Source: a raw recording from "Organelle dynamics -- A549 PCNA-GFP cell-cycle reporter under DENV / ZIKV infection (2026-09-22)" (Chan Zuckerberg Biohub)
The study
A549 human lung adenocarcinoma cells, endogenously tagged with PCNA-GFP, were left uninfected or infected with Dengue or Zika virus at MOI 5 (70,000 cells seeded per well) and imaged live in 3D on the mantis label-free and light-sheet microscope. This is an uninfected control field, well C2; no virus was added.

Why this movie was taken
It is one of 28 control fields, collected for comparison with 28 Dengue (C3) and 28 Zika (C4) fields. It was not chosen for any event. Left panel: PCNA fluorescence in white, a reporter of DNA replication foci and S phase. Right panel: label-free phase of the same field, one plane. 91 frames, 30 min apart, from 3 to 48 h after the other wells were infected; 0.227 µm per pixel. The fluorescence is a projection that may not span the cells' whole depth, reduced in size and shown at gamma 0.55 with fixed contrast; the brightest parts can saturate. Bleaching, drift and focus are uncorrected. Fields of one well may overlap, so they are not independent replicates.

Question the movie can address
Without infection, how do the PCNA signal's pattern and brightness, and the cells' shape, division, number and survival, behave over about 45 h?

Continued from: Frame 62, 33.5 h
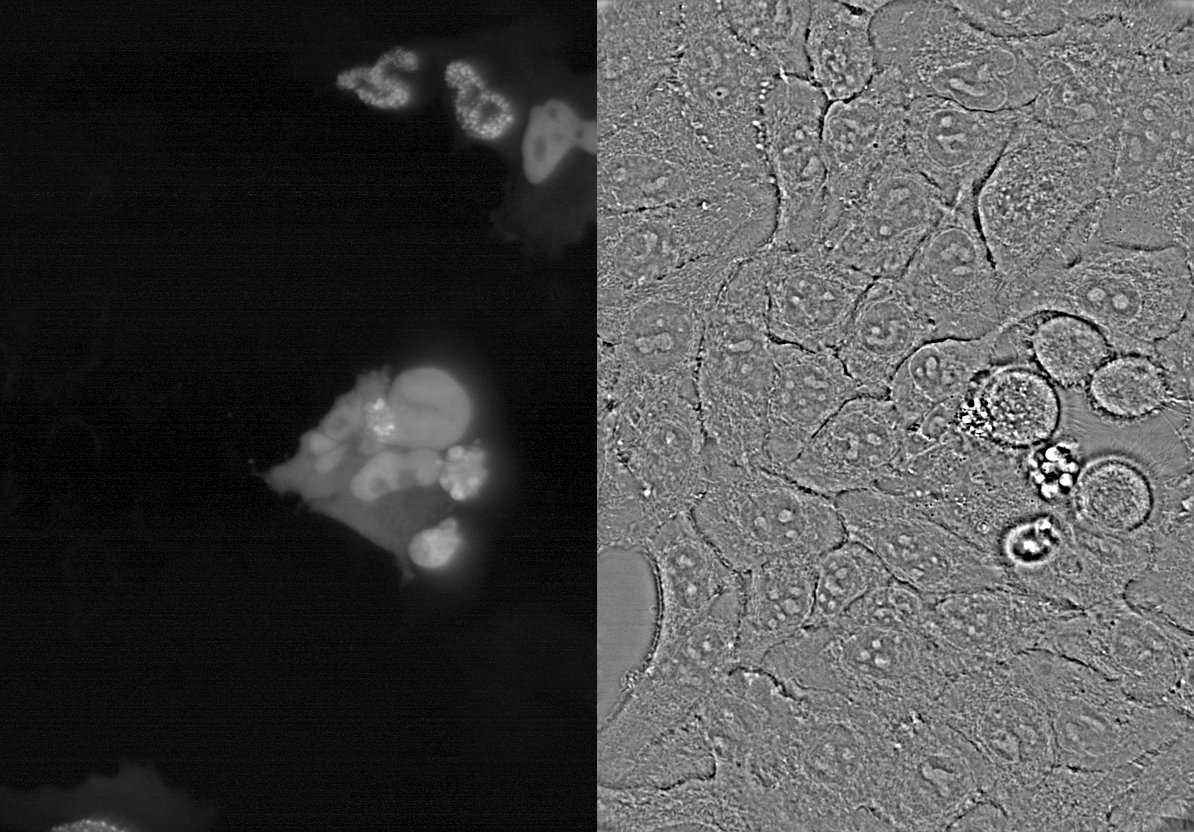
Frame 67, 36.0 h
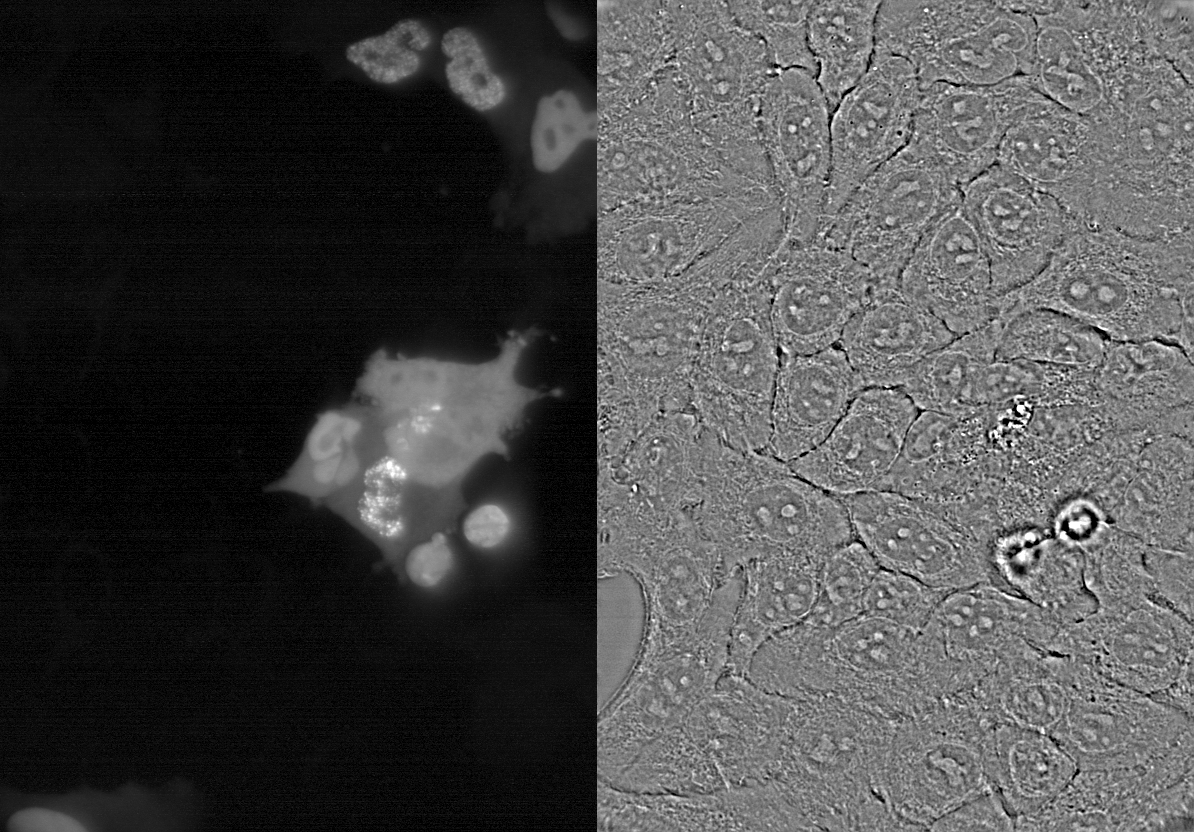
A central daughter starts its next S phase: its misshapen nucleus is smooth at 35.5 h and packed with intense PCNA foci at 36.0 h. Its G1 of about 9 h is close to the 10–10.5 h of the first upper daughter, so the irregular nucleus did not prevent replication; its sister stays smooth.

The budded cell divides by 34.0 h and its daughters flatten by 34.5 h. Their nuclei stand out only weakly at 36.0 h, clearer in one daughter than the other, so PCNA reimport again looks slow, though bright cytoplasm may mask it. The old granules lie among these daughters, and their uptake remains unresolved.

The lowest reporter cell loses its foci by 35.0 h, about 16 h after S began, and probably enters G2, though it is only partly in view. Two upper daughters keep replicating; the third waits.

Non-reporter cells also divide and respread. A flat upper cell reaches cytokinesis within 30 min, and spreading daughters fill the open gap. The two corpses, now compact, are displaced away from the central cells.

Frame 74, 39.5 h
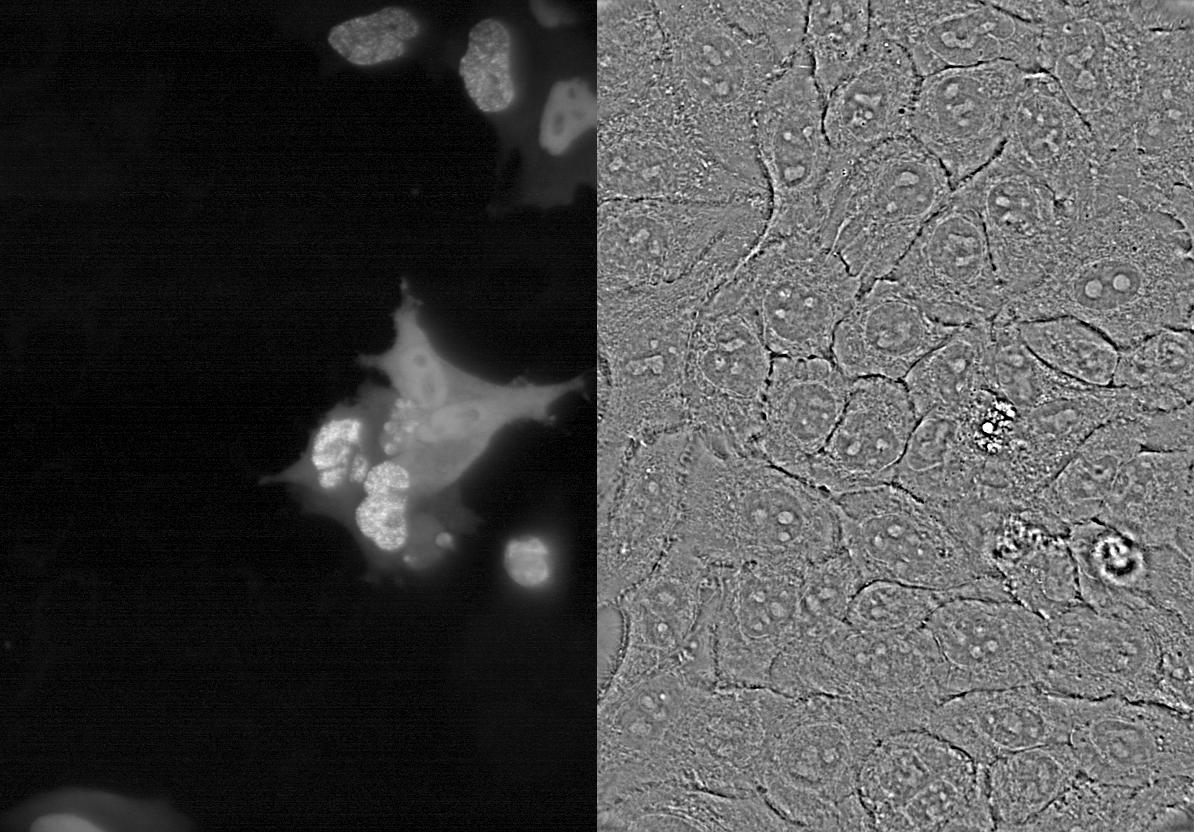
The second central daughter starts S phase. Its misshapen nucleus is smooth at 37.5 h and packed with PCNA foci by 38.0 h, after a G1 of about 10.5–11 h. It follows its sister by about 2 h, and both keep replicating with lobed nuclei.

The budded cell's daughters rebuild nuclei at different rates. One is outlined around two nucleoli from about 36 h; the other's outline becomes clear only by 38.0–38.5 h, about 4 h after division, and much PCNA remains cytoplasmic in both. They spread on long protrusions, without the fate of the earlier troubled pair.

One corpse collapses. By 37.0 h it becomes a dim sphere and loses its refractility, leaving small bright remnants by 38.0 h. This abrupt loss suggests membrane rupture releasing soluble PCNA, though engulfment and digestion could contribute. The other corpse stays bright.

Two upper daughters remain in S with finer, more even foci; the third still waits. The lowest cell shows no mitosis 4.5 h after its foci vanished, so its G2 seems unusually long. A non-reporter cell rounds by 37.0 h, cleaves by 38.0 h and respreads, as the sheet narrows its remaining gap.

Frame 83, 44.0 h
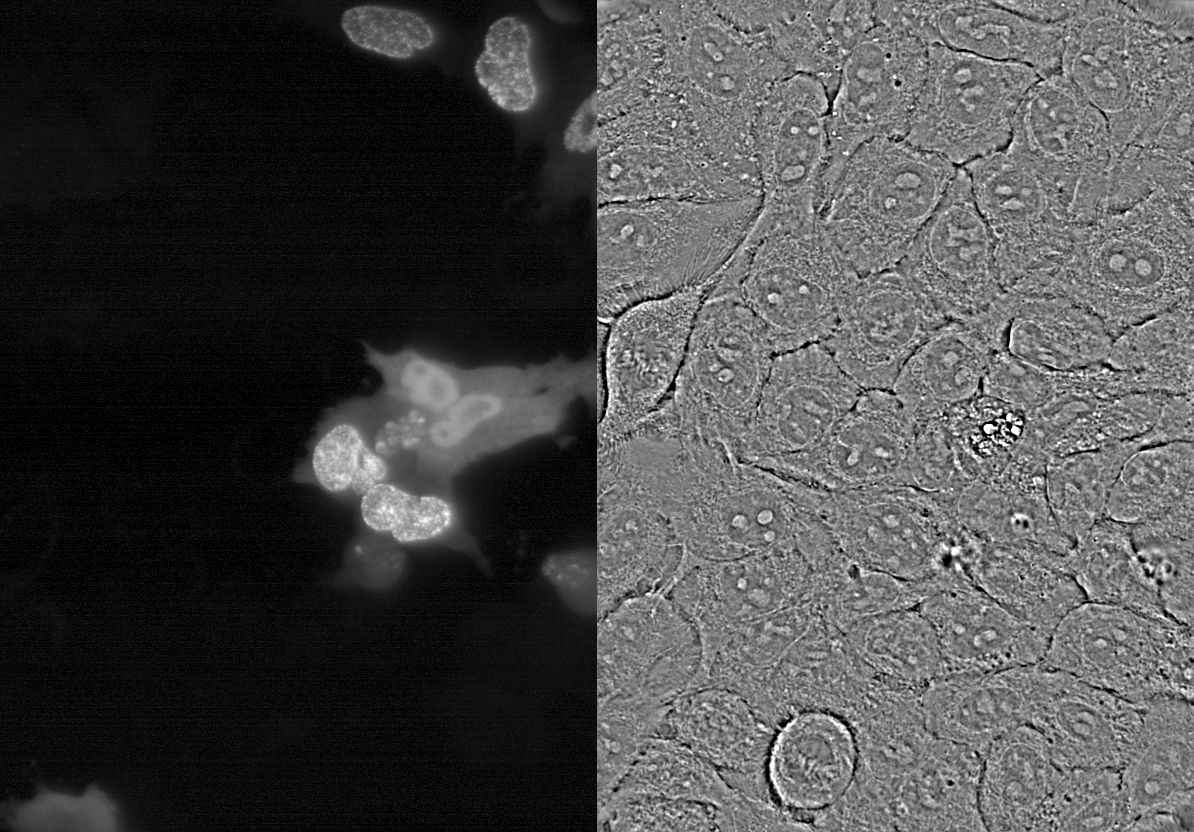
The last upper daughter finally starts S phase: its PCNA is smooth at 41.5 h and gathered into coarse foci by 42.0 h, after a G1 of about 18.5 h, against 10–11.5 h in its two relatives. Similar ancestry therefore does not fix the length of G1. Those relatives now have PCNA along the nuclear rim and in interior patches, a mid-S pattern 11–12 h after onset. The central daughters keep replicating in lobed nuclei, while the budded cell's daughters show smoother, better-defined nuclei, consistent with G1.

The second corpse collapses between 42.5 and 43.0 h, its PCNA dimming and its refractility vanishing together. Repeating the first corpse's abrupt end, it favours late membrane rupture.

The lowest reporter cell, only partly in view, probably enters mitosis at 40.5 h: its nucleus is intact at 40.0 h, then the cell is round with PCNA dispersed through it. Its G2 of about 5.5 h was long but not a permanent arrest. What remains in view flattens by 41.5 h and is knobbly at 43.0 h, with PCNA still cell-wide; its daughters are not resolved.

The sheet closes the last open substrate in view by 42.0 h. Non-reporter cells still round up as it crowds, one spherical at 43.0 h and flat by 43.5 h, another spherical at 44.0 h, so proliferation continues.

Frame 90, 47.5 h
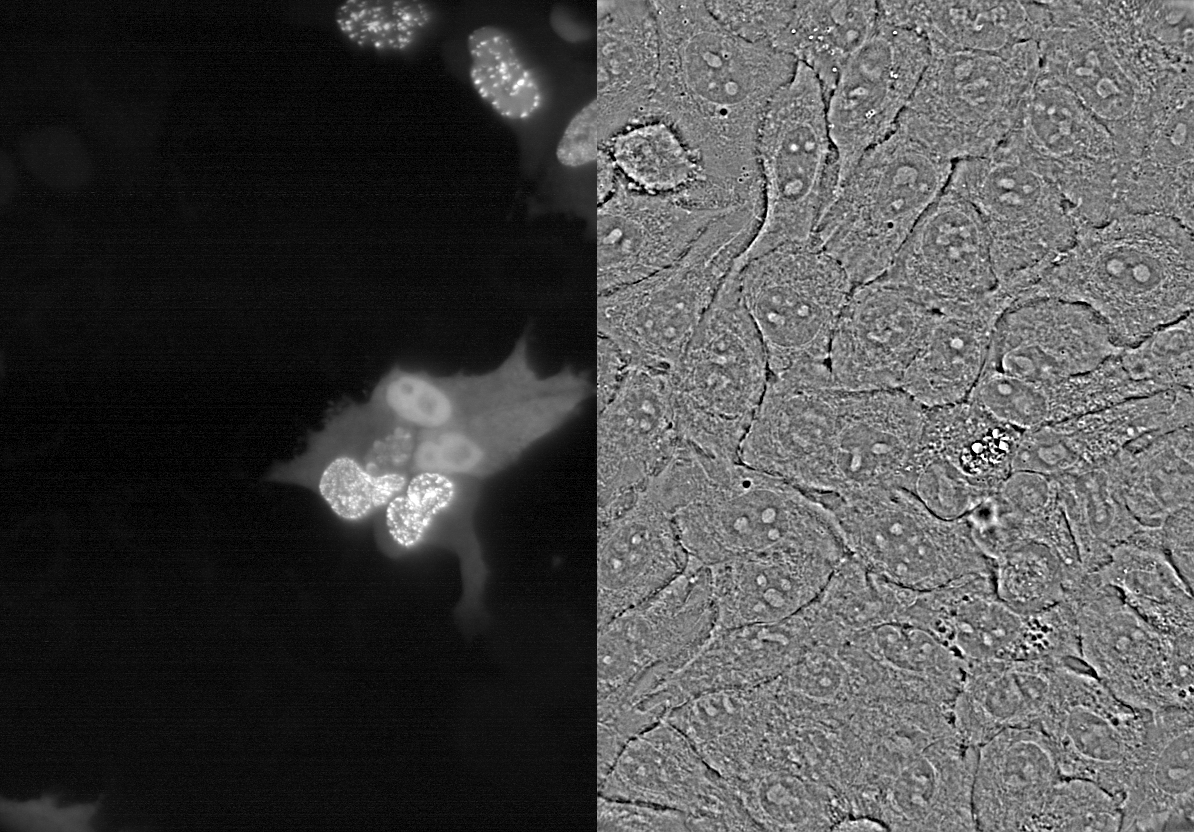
The two earlier-starting upper daughters reach late S. Their rim-and-patch PCNA pattern breaks into fewer, brighter clusters between 45.0 and 47.5 h, as expected when late heterochromatin is copied. At about 15 h after onset neither has finished, so this generation's S phase is at least close to the earlier 15–17 h. The central daughters, 9.5–11.5 h into S, turn mid-S: foci bead the rims of both lobed nuclei.

The budded cell's daughters form rounder, smooth nuclei around clear nucleoli by 46.0 h. They still lack foci about 13.5 h after division, fitting a long G1, and much PCNA stays cytoplasmic. The old granules persist undigested beside them, now over or within the dimmer cytoplasm of a central daughter.

The faint PCNA-bearing remnants fade or leave by 46.0 h, probably by detachment or breakdown.

An elongated non-reporter cell divides into two by 44.5 h, and the spherical one has flattened by 45.0 h. Another, with barely detectable reporter, is round on retraction fibres at 47.0 h and has become two PCNA-filled bodies parted by a cleft at the field's border by 47.5 h, so crowding has not stopped proliferation.

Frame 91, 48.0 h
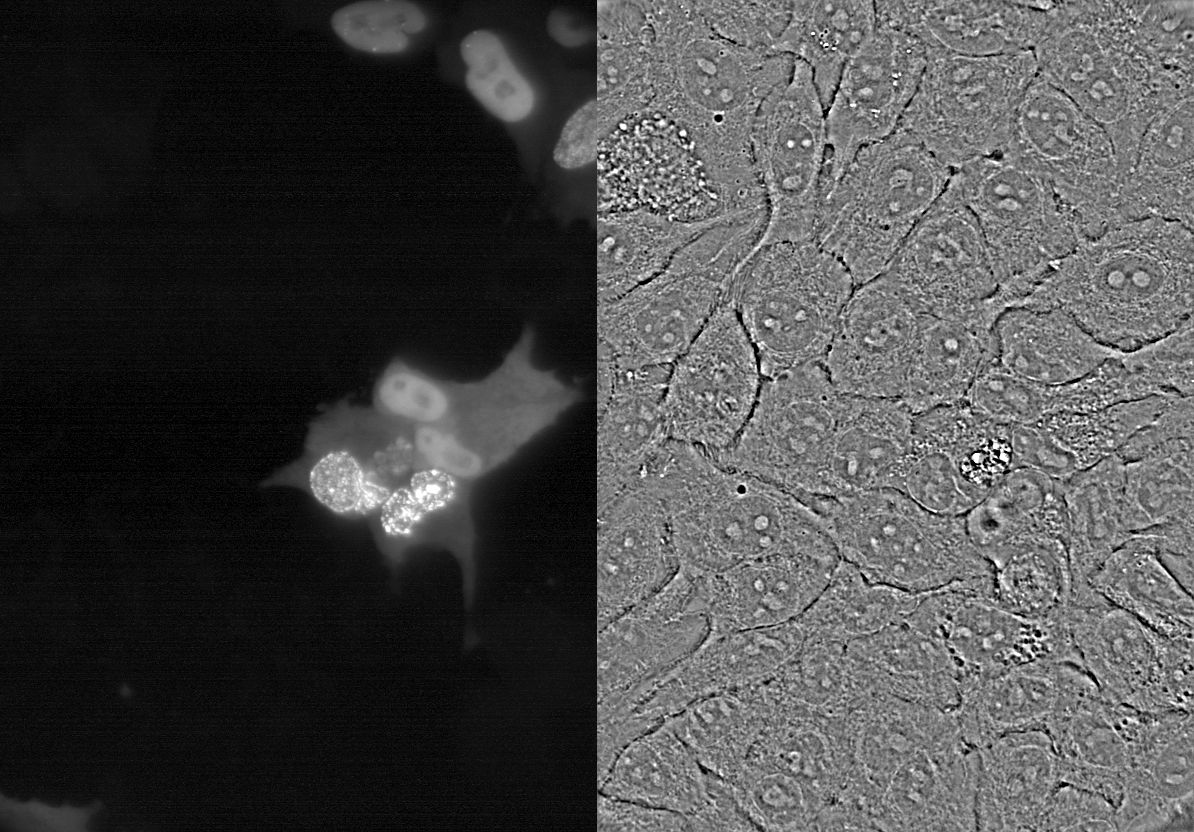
Both earlier-starting upper daughters essentially complete DNA replication in this last half hour. Their many bright late-S PCNA clusters give way to smooth nucleoplasm around dark nucleoli in one and a few small remnants in the other, so most clamps have been unloaded into the soluble pool. Their S phase of about 15–16 h matches the previous generation's, and its end is again abrupt. Their later-starting relative keeps its foci.

The central daughters continue replicating. The more deeply lobed nucleus gathers PCNA into larger, brighter clusters, suggesting approach to late S, while its sister keeps finer, rim-beaded foci. The budded cell's daughters still wait, probably in G1.

The faintly labelled cell that divided near the border is leaving mitosis. The daughter in view flattens into a broad mass of refractile blebs, with faint PCNA still spread through it and through its partner at the border. The pair born at 16.0 h passed through the same blebbing state and then spread with visible nucleoli, so vigorous blebbing at mitotic exit explains this better than death, although the recording ends before it recovers. The surrounding sheet stays intact.

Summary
These uninfected A549 cells form an unsynchronised, proliferating sheet. PCNA is diffuse in G1 and G2 nuclei, gathers into foci while clamps work at replication sites, and spreads through the cell once the envelope breaks down. Five reporter cells were followed through S phase (onsets 3.5–19 h), and each took about 15–17 h. Foci began bright, became finer and more even, often moved to the nuclear rim, then merged into late clusters that vanished within about an hour. Mitosis usually followed 1–2 h later, but after about 5.5 h in the lowest cell, whose daughters were not resolved. Daughters re-entered S from 32 h, after G1s of about 9–18.5 h. Two finished by about 48 h, repeating the long S phase.

One division at 7.5–8 h led to prolonged blebbing, and both daughters died, at 29.5–30 h and 32.5 h. Non-reporter cells kept dividing, and by 42 h the sheet had filled the open substrate in view, about 23% of the field at 3 h.

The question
The movie answers this partly. PCNA pattern is clearest: foci at 11.0 h, late clusters at 24.5 h, and a dispersed mitotic pool at 33.5 h all fit normal replication and division, and new foci after mitosis show continued cycling. Cells stayed flat and nucleolated, rounding briefly to divide. Number rose and open substrate closed between 3.0 and 42.0 h, although migration also contributed and cells were not counted. Survival was high but incomplete: one body was dying at the start and two sisters died later. A granular cell at 48.0 h is probably blebbing after division, since a similar pair at 16.0 h recovered. Brightness cannot be quantified, given saturation, gamma and uncorrected bleaching. Few reporter cells, several related, cannot set population rates, and this movie alone cannot show viral effects.

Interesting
First, S phase lasted 15–17 h, against mean values of 7.6–10.1 h scored from PCNA foci in three other human lines (PMC6423720). Four reporter cells in two other control fields of this well took about 14.5–15.5 h, so it is not peculiar to this field. The timing is fairly secure; the cause is not. The A549 line itself, tagged PCNA, illumination or replication stress could slow replication. Compare EdU pulse timing in untagged and unilluminated cells, and measure DNA fibres and γH2AX.

Second, several reporter daughters rebuilt lobed nuclei, some visibly regaining nuclear PCNA only after about 1–4 h; central and upper daughters with such nuclei still replicated. One upper pair recovered within 0.5 h. I am confident of the irregular shapes, less so of slow import, because bright cytoplasm can hide nuclei. Chromosome missegregation or faulty envelope assembly could explain it. Image H2B and lamin reporters, varying light dose.

Third, both sisters of the troubled mitosis died about 21–24 h later, within 3 h of each other. This suggests inherited damage, but one pair could be coincidence. Track many sister pairs with caspase and p53 reporters, and test whether correlated death follows induced missegregation.

